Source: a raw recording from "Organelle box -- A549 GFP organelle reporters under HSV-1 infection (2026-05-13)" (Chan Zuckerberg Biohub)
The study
Live A549 human lung adenocarcinoma cells, each well carrying one GFP-tagged organelle marker, are left uninfected or given mCherry-tagged herpes simplex virus 1 (HSV-1) at MOI 3, and imaged by spinning-disk confocal every 3 h.

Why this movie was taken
It is one of 15 infected fields (well B5) with the RPL36 marker; 8 uninfected fields (well A5) are the control. Nobody chose it for what it shows. Four panels show one field: top left, GFP-tagged RPL36 (ribosome marker), a maximum projection that may not span the whole cell depth; top right, label-free phase reconstructed from brightfield, one plane; bottom left, the virus's mCherry, which fills infected cells, one plane; bottom right, Hoechst (DNA), one plane. There are 8 frames, at 0, 3, 6, 9, 12, 15, 18 and 21 h after virus was added; 0.352 µm per pixel. Fluorescence is reduced in size, with gamma 0.7 and fixed contrast; the brightest parts can saturate. Bleaching, drift and focus are not corrected. Cells can move, divide or detach unseen between frames, and fields of one well may overlap.

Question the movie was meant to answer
Do the RPL36 signal, cell shape, nuclei and viral mCherry change over 21 h after virus is added, and if so when and in which cells?

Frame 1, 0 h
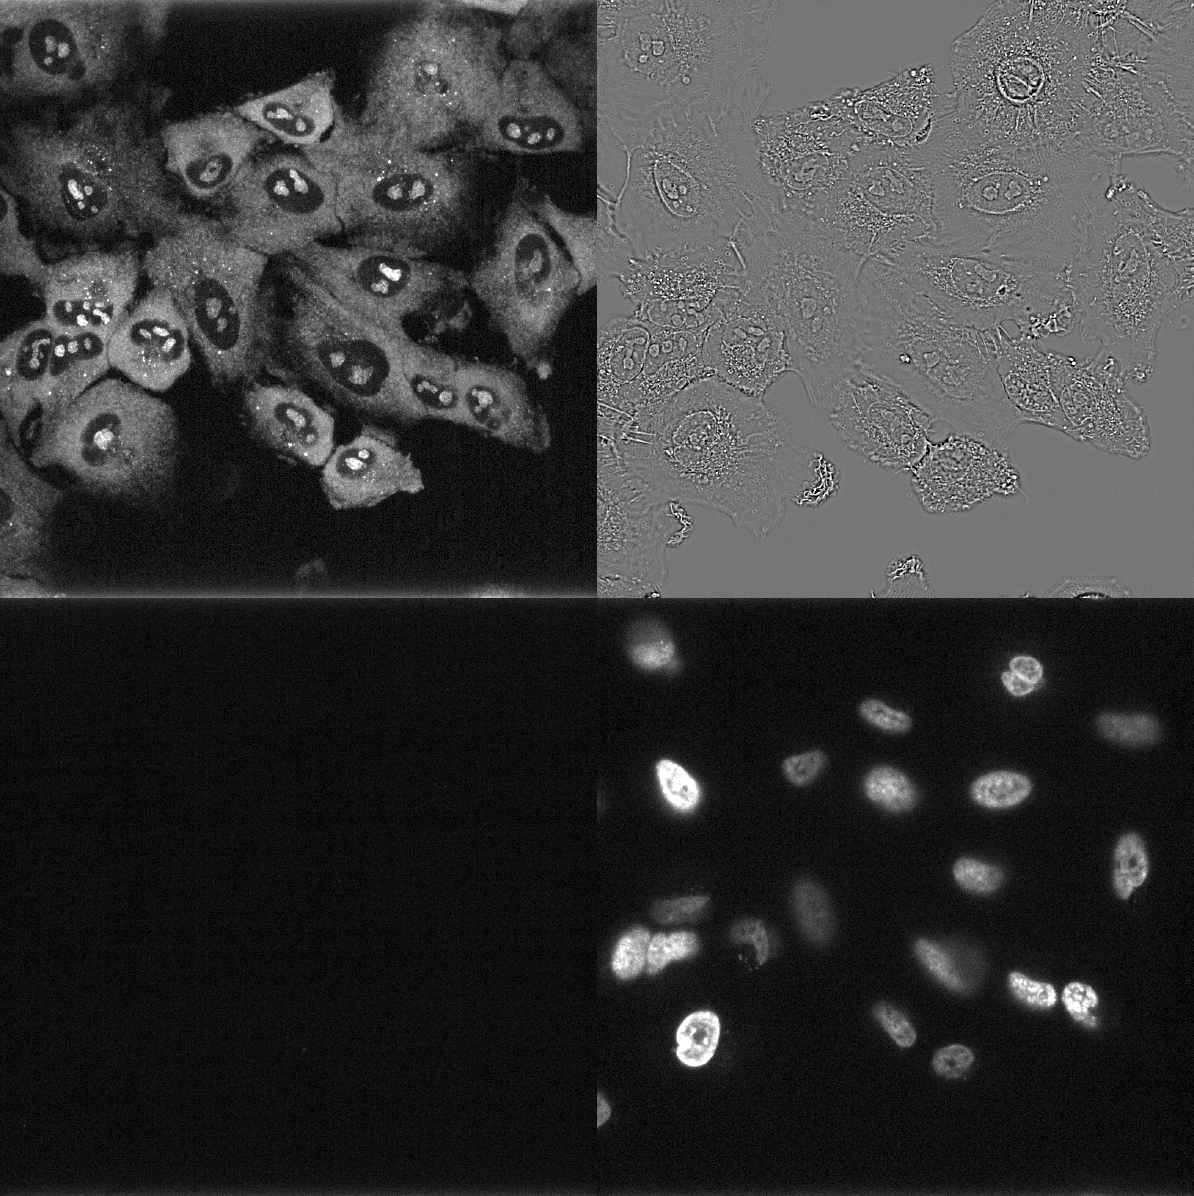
These A549 lung epithelial cells are busy making ribosomes and show no sign of viral gene expression yet. RPL36 is a protein of the large (60S) subunit. It is made in the cytoplasm, imported into the nucleus, assembled onto ribosomal RNA in nucleoli, and exported again within pre-60S particles. The GFP tag therefore marks both ends of that route: most nuclei hold one to several bright nucleoli in a dark nucleoplasm, surrounded by a diffuse, ribosome-rich cytoplasm. The dark nucleoplasm suggests that little RPL36 lingers in transit.

The cells are mostly spread and attached in a subconfluent sheet, and many nuclei are smooth ovals with Hoechst-poor nucleolar gaps. One upper cell already has a compact, lobed nucleus and weak nucleolar RPL36, so not every abnormality here can be blamed on infection. Hoechst brightness varies between cells, partly because one plane cuts nuclei at different depths.

In other work, HSV-1 delivers its DNA into the nucleus, builds replication compartments that displace chromatin and alter nucleoli, degrades host mRNA, and keeps ribosomes translating viral messages. The viral mCherry must be newly made, and it is at background everywhere, as expected at 0 h; this does not show which cells have taken up virus.

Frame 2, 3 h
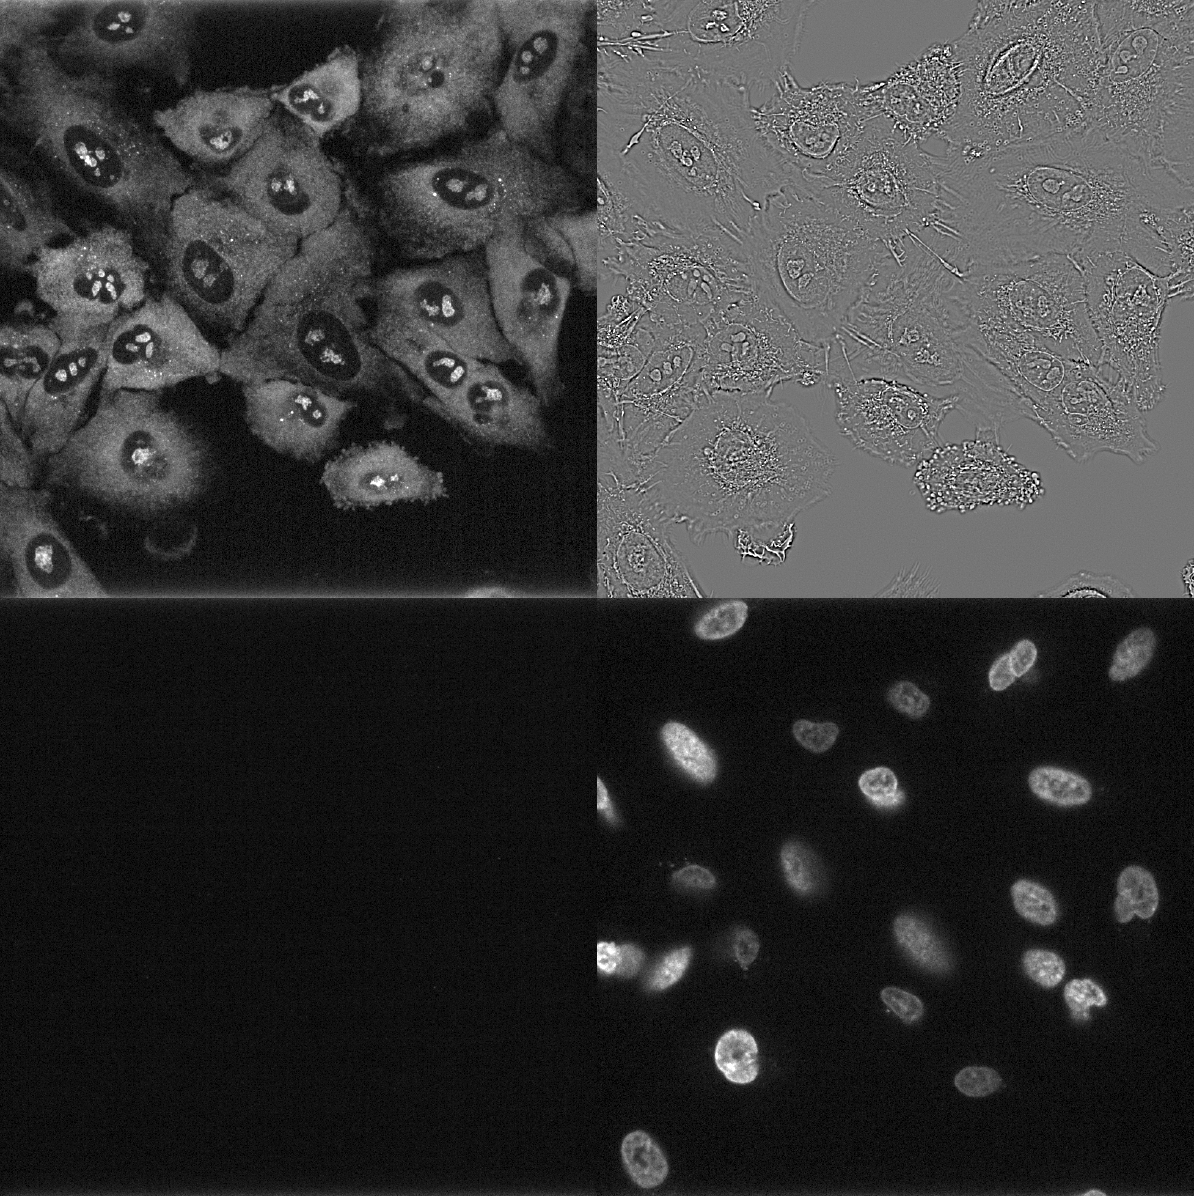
The cells are still making ribosomes and moving normally, with no detectable viral gene expression. RPL36 remains concentrated in bright nucleoli within mostly dark nuclei and is spread through the cytoplasm, so there is no field-wide sign that 60S assembly or export has failed. Viral mCherry is still at background. In other work, HSV-1 immediate-early genes can be active by about this time, but the fluorescent protein must also accumulate and mature, so infection may already be under way unseen.

Cells have crawled and reshaped over 3 h. The lowest cell of the cluster has separated from its neighbour and has a beaded, knobbly margin, probably from edge retraction or blebbing, although its nucleoli stay bright. One central nucleus now looks indented, with smaller nucleoli in a less dark nucleoplasm; rotation or focus could contribute. The upper cell with the lobed nucleus remains broadly spread, so that shape probably reflects a stable bilobed or binucleate state rather than early death. None of these changes can yet be assigned to virus.

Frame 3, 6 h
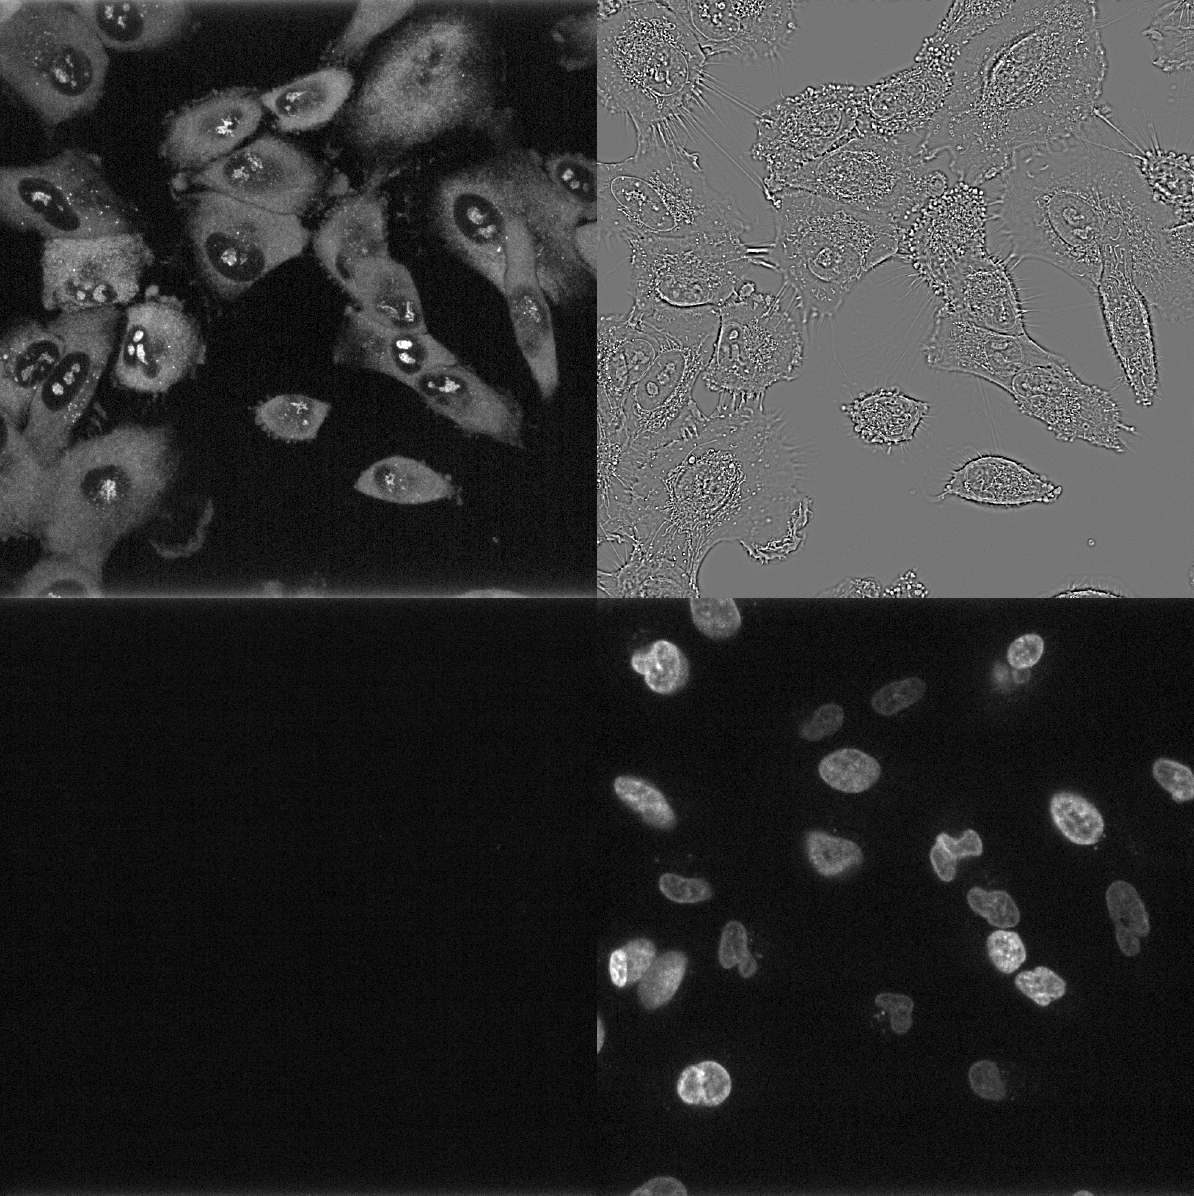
Many cells are pulling in and losing contact with their neighbours, and RPL36 is becoming less sharply sorted between nucleolus and nucleoplasm in some of them. Cells cover about 53% of the field, down from about 73% at 3 h, and fine fibres trail from several margins where cells probably retracted from old attachments. The two isolated lower cells are small or spindle-shaped. In these two and several contracted cells of the upper and central groups, nucleoli are smaller or fragmented and the nucleoplasm is nearly as bright as the cytoplasm. Broader cells such as the one at upper right of centre keep dark nucleoplasm and compact nucleoli.

RPL36 may be leaving disturbed nucleoli or stalling before export, but thicker cytoplasm over the nucleus would also fill it in a maximum projection. More nuclei are notched or lobed, probably folding as cell tension falls.

mCherry remains at background. However, cells in two uninfected fields spread further over the same interval and kept their RPL36 sorting, so infection is the likely cause of the retraction as a whole, although it cannot yet be proven in any single cell.

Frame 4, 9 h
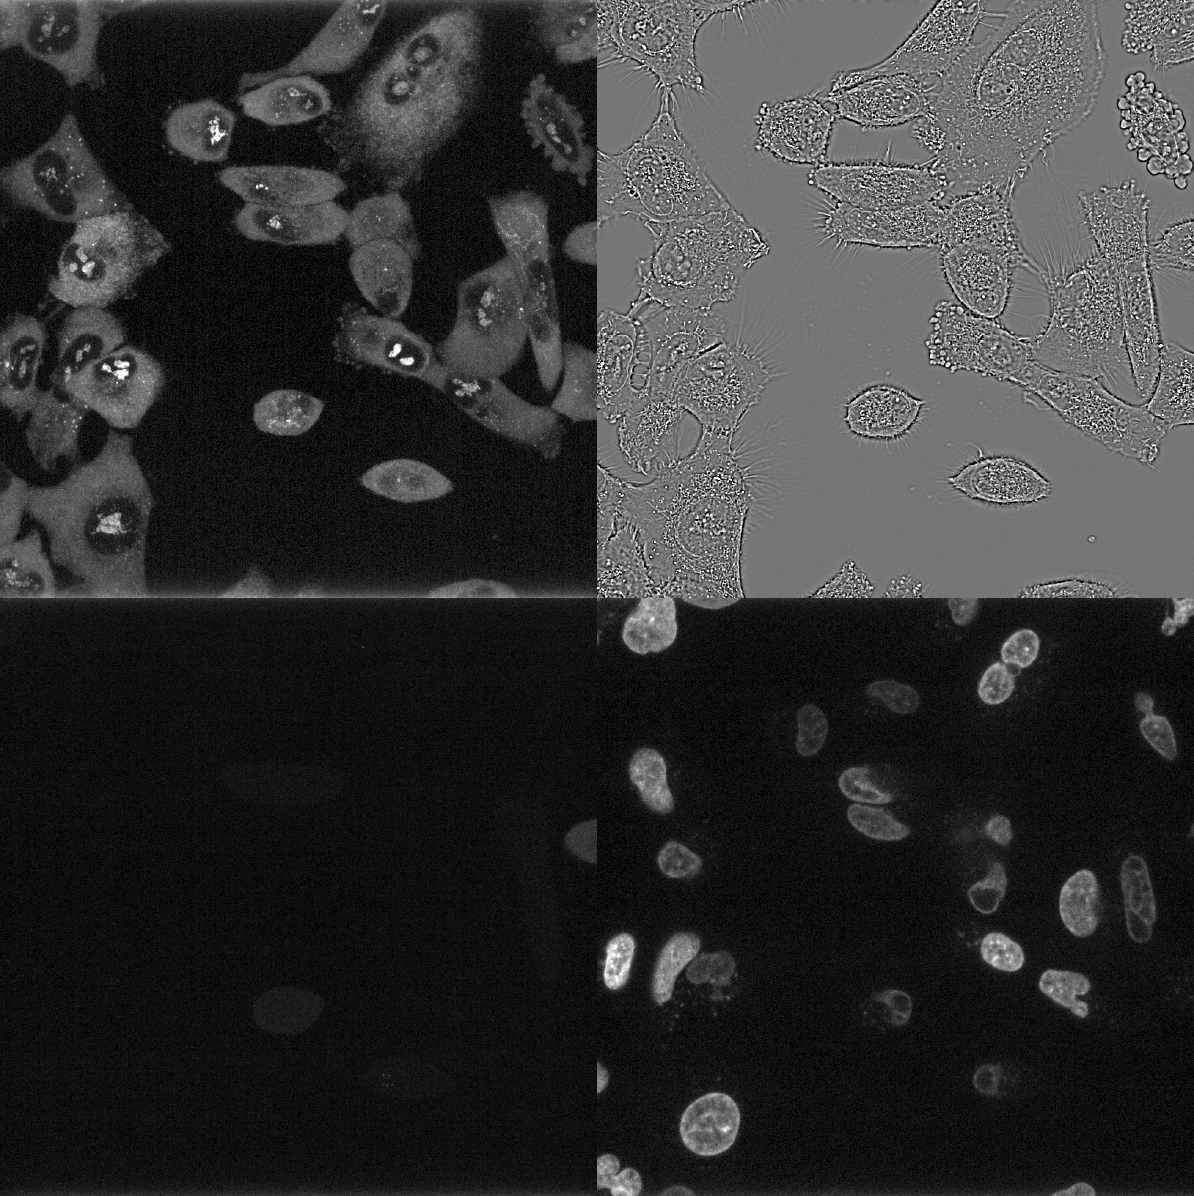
Viral gene expression is now detectable, and it appears in cells whose nuclei are already being rebuilt. mCherry is clearest in a cell at the right edge and fainter in the rounder isolated cell. It is barely above background in the isolated spindle cell, the upper cell of the central flattened pair and the elongated cell at right. Both isolated cells had blurred RPL36 sorting at 6 h, so this supports infection as the cause there.

In the isolated cells, the elongated cell and the mCherry-positive cell of the flattened pair, Hoechst now outlines a rim or crescent around a DNA-poor interior, probably chromatin pushed outward by viral replication compartments. RPL36 nucleoli have shrunk to a speck in the spindle cell and scattered into spots and threads in the rounder one, so 60S assembly is probably disrupted. Two joined cells touching the flattened pair show similar nucleolar loss, and one a hollowed nucleus, without clear mCherry; they may be infected but below detection.

Other cells keep bright nucleoli in dark nucleoplasm. One of them, at upper right, is blebbing all round without mCherry, so its cause remains open.

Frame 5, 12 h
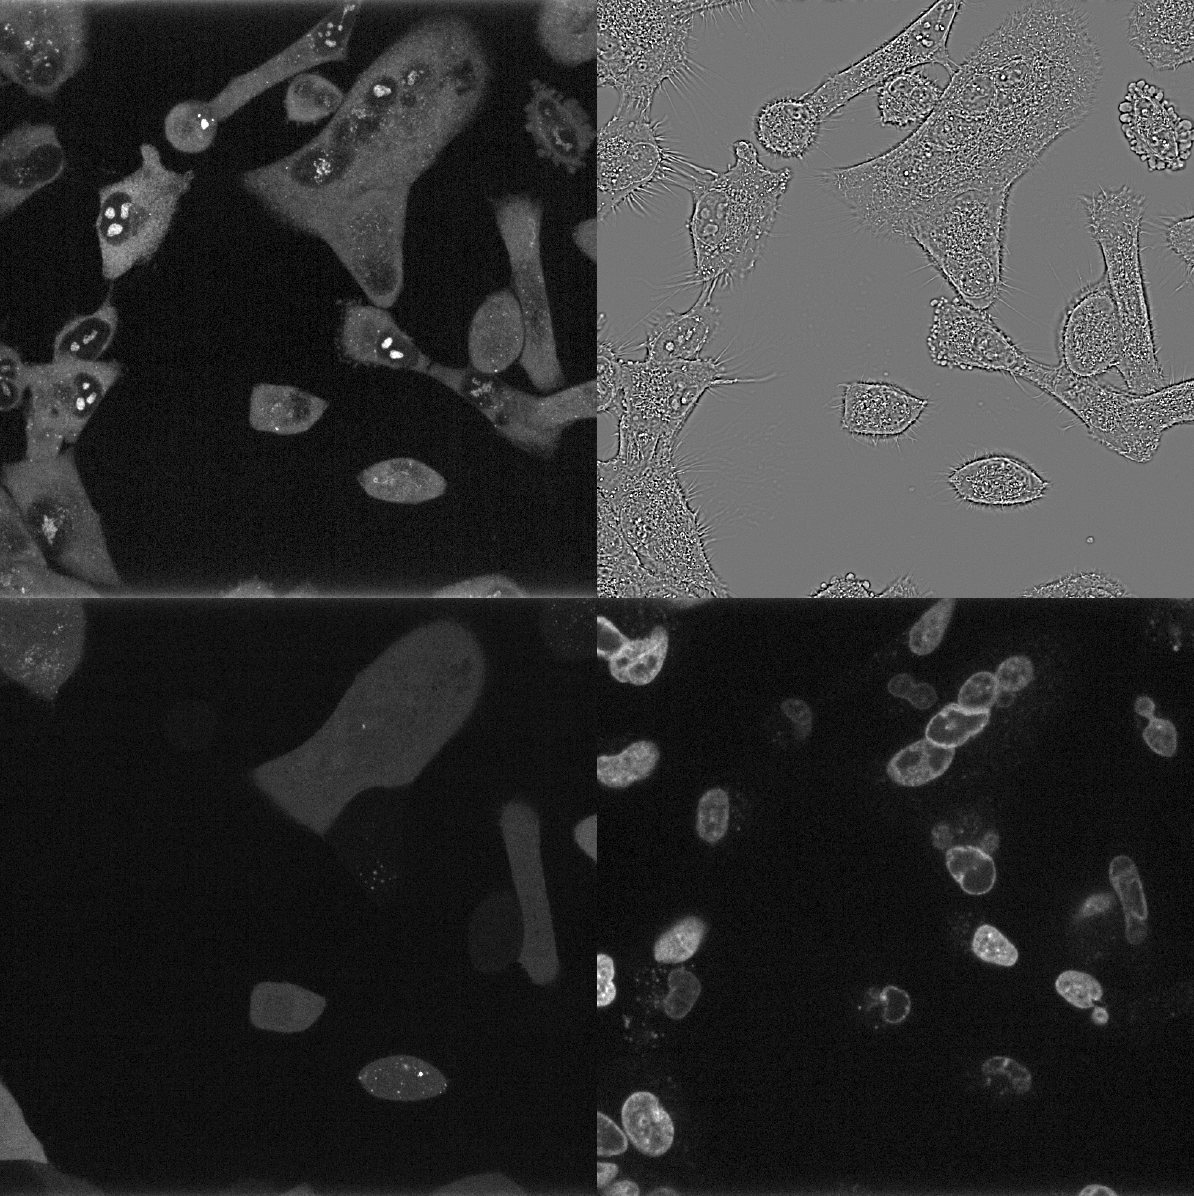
Infected cells are now making viral protein strongly, and some appear to have fused. The large binucleate upper cell and the adjoining flattened pair now form one body with four nuclei in a row, filled evenly by mCherry. At 9 h only one of these three cells was faintly positive, so cytoplasm has probably mixed through a virus-induced syncytium, as HSV-1 glycoproteins can cause in other work. The merger itself fell between frames.

The two joined cells that touched the pair at 9 h seem to have merged as well: in their place lies one body with a hollowed main nucleus, smaller nuclear profiles beside it and no boundary inside it. It remains separated from the syncytium by a visible boundary and holds mainly mCherry puncta.

The right-hand elongated cell and both isolated cells have brightened, and their chromatin stays hollowed or marginalized. Beside the elongated cell, its broad neighbour has rounded, lost its nucleolar RPL36 and gained faint mCherry, so nucleolar breakdown can be nearly complete while reporter is still low. The order is not fixed: a rounded upper-left cell has faint mCherry but an intensely bright nucleolus, and two syncytial nuclei still hold bright nucleoli.

Several mCherry-negative cells in the left cluster keep compact, bright nucleoli, which argues against bleaching as the cause.

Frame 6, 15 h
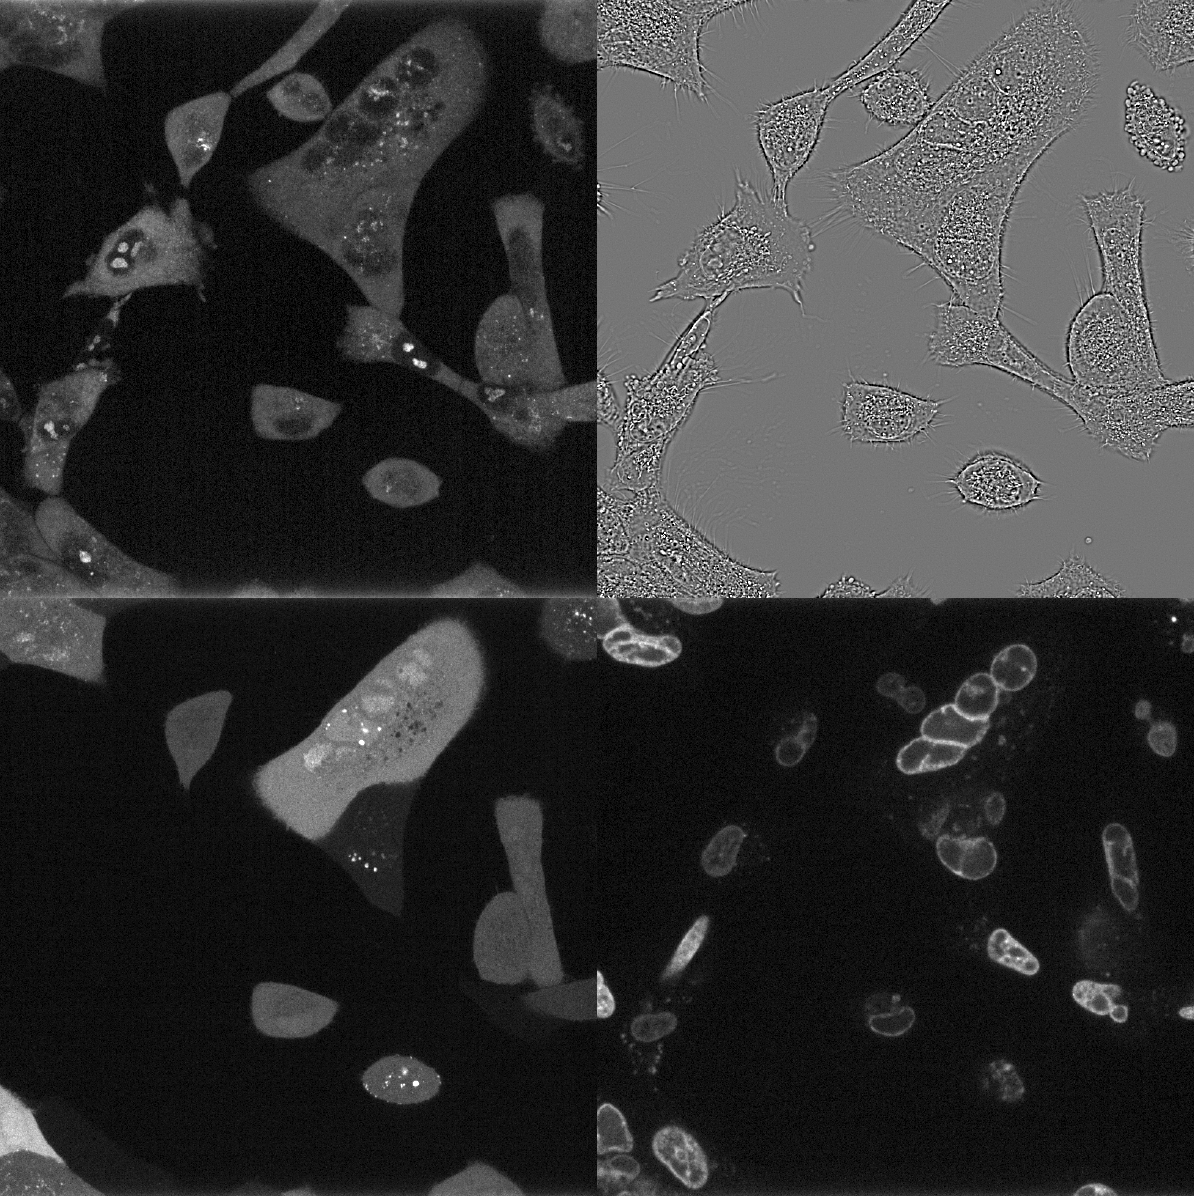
Infection is moving into late expression within the syncytium and reaching detectable levels in more cells. The four-nucleus syncytium now holds about three times more mCherry than at 12 h, including brighter patches inside its nuclei. Hoechst reduces those nuclei to thin-rimmed shells that are only slightly larger than at 12 h, and their RPL36 nucleoli have mostly dimmed to specks in a dark nucleoplasm; other RPL36 granules lie outside the nuclei. Viral replication compartments have probably expanded and pushed chromatin aside, with mCherry concentrating in those DNA-poor interiors. Small mCherry-free holes beside the nuclei suggest vacuoles.

The sharp step in mCherry shows the body below has not fused with the syncytium: it has gained only faint diffuse signal, although its main nucleus is hollowed too. The rounded neighbour has caught up with the elongated cell. The formerly round upper-left cell has become kite-shaped and clearly mCherry-positive, with a weaker but still bright nucleolus.

In the central pair, the chain of two cells just below, the right-hand cell is now faintly positive and one DNA-poor hole has opened in its nucleus. Its left partner has no detectable mCherry and keeps two bright nucleoli, yet several DNA-poor holes now perforate its chromatin, more than its nucleoli explain. Replication compartments have probably begun to grow there before either nucleolar loss or reporter.

The ruffled left cell is also negative, but its nucleoli have dimmed, so early infection or focus are both possible. The blebbing cell persists, still negative.

